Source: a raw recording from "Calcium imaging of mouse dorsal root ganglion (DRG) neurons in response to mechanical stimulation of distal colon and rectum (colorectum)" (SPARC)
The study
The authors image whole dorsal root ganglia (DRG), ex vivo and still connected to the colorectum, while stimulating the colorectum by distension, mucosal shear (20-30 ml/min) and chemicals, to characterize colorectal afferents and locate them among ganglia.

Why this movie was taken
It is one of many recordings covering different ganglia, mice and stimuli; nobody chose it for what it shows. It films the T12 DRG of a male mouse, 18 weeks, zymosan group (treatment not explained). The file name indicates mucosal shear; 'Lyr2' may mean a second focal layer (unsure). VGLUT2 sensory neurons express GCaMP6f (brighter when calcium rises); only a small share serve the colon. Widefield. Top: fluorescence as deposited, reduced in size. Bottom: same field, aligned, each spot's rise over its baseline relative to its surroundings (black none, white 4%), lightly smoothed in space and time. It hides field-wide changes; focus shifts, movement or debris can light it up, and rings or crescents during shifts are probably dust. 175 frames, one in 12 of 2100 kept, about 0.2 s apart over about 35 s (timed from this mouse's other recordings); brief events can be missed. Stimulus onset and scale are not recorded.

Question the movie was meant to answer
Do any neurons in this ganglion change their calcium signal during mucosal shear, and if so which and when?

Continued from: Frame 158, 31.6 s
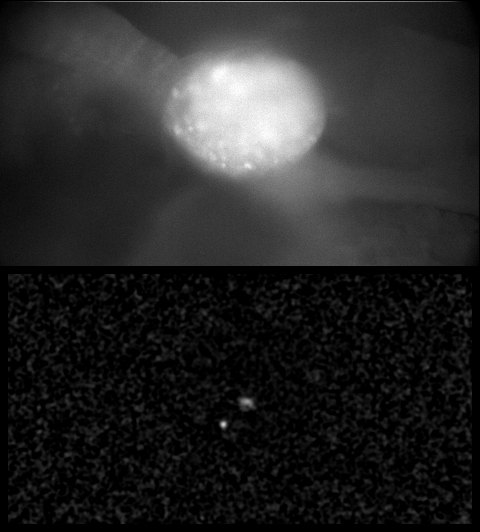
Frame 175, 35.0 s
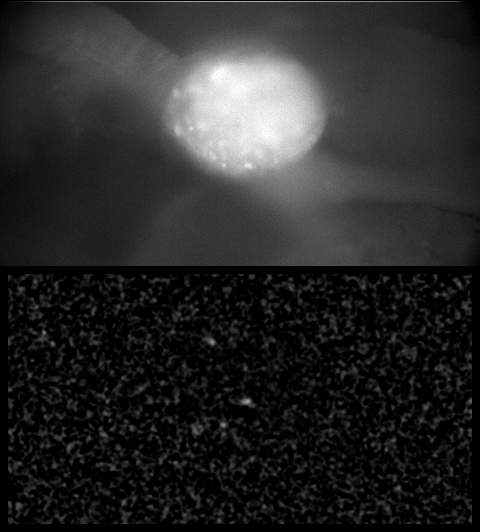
The lower-margin neuron probably fires in another short bout. Its calcium falls to roughly a third of its plateau by about 32.6 to 32.8 s, recovers from 33.4 s, is bright again at 33.8 to 34.4 s, and drops by 35.0 s. This refill in the same sharp soma means the fading at 31.6 s was not simple adaptation; intermittent spike trains, with clearance between them, fit better.

The signal beside the first neuron fills out around 32.8 to 33.4 s while this cell is weak, then narrows somewhat by 35.0 s. It has now held one place for over eight seconds, so a neighbouring neuron with sustained raised calcium is likelier than movement.

A small spot in the upper ganglion, toward the upper trunk, is hinted at 34.2 to 34.4 s and climbs steadily in one place to 35.0 s. It is probably another neuron starting to fire, but background noise is higher in this last frame and the recording ends before any decay.

Overall, a few neurons change calcium at different times; without stimulus timing, none can be called shear-evoked.

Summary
Sensory neurons in this ganglion carry spikes from peripheral endings. Spikes reaching the soma open calcium channels, so GCaMP6f brightens, then fades over 1 to 2 s as calcium is cleared (PMC6513768). Most of the ganglion stayed quiet. One neuron in its lower half held raised calcium from 0 s, then ran down smoothly from about 8 s and reached baseline between 17 and 20 s. A lower-margin neuron fired in bouts: brief ones near 2.8 and 4.4 s, probably one at 12.5 s, one from 14.9 to 17.3 s, and a long one from 20.1 s that weakened near 32.7 s, partly recovered by 33.8 s, then fell. A broad, probably deep upper neuron faded by about 5 s and fired again, weakly, near 24, 26 and 27.8 s. Two others gave single transients, one near the upper trunk (23.7 to 25.7 s) and one facing the lower trunk (27.4 to 31.2 s). From 8.4 to about 14.3 s the ganglion was pulled and settled back, distorting signals. A signal beside the first neuron from 26.4 s is probably a neighbouring cell; one rising in the upper ganglion at 35.0 s is cut off by the end.

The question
Partly. Some neurons do change calcium during this recording. The lower-margin neuron is the clearest: the same sharp soma rises and falls repeatedly, including at 2.8 s, before any movement. The first neuron is active from 0 s, and at 8.6 and 12.1 s its filled soma stands apart from hollow movement crescents. The upper-trunk, lower-trunk and diffuse upper cells are probable responders. The late signal beside the first neuron sits about a soma diameter away and appears without crescents, so a neighbour is likelier than movement or that cell refiring. Without stimulus timing, the movie cannot show that any change was shear-evoked, or that these cells serve the colon. The onsets are scattered and some activity precedes the pull, which gives no sign of one common trigger.

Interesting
1. The first neuron holds calcium for over 15 s, whereas the lower-margin neuron fires in separate bouts. They could be different afferent types, or spontaneously active cells. The difference is fairly certain, its cause is not. Mucosal colorectal afferents are generally silent at rest and answer stroking with a brief burst (PMC6288476), so the long discharge is not typical of them. Repeated timed shear with no-flow controls, plus single-fibre recording, would test it.

2. Some of these cells also fire in other recordings of this ganglion. The lower-trunk and diffuse upper positions brighten in the same-layer recording probably made during distension, and the first neuron's position switches on late in the other shear recording. The lower-margin cell stays quiet in both. Activity under both stimuli could mean spontaneous firing, or endings sensitive to stretch and shear. Confidence is moderate for the matched positions, low for the cause. No-stimulus recordings of the same focal layer would decide.

3. A faint tail below the lower-margin soma could look like its stem axon, but it is already there at 17.5 to 19.7 s, while the soma is silent, and barely changes when the soma fires. A separate neighbour or slow baseline drift is likelier. Confidence is moderate. Confocal imaging with sparse dye filling would show whether it is continuous with the soma.

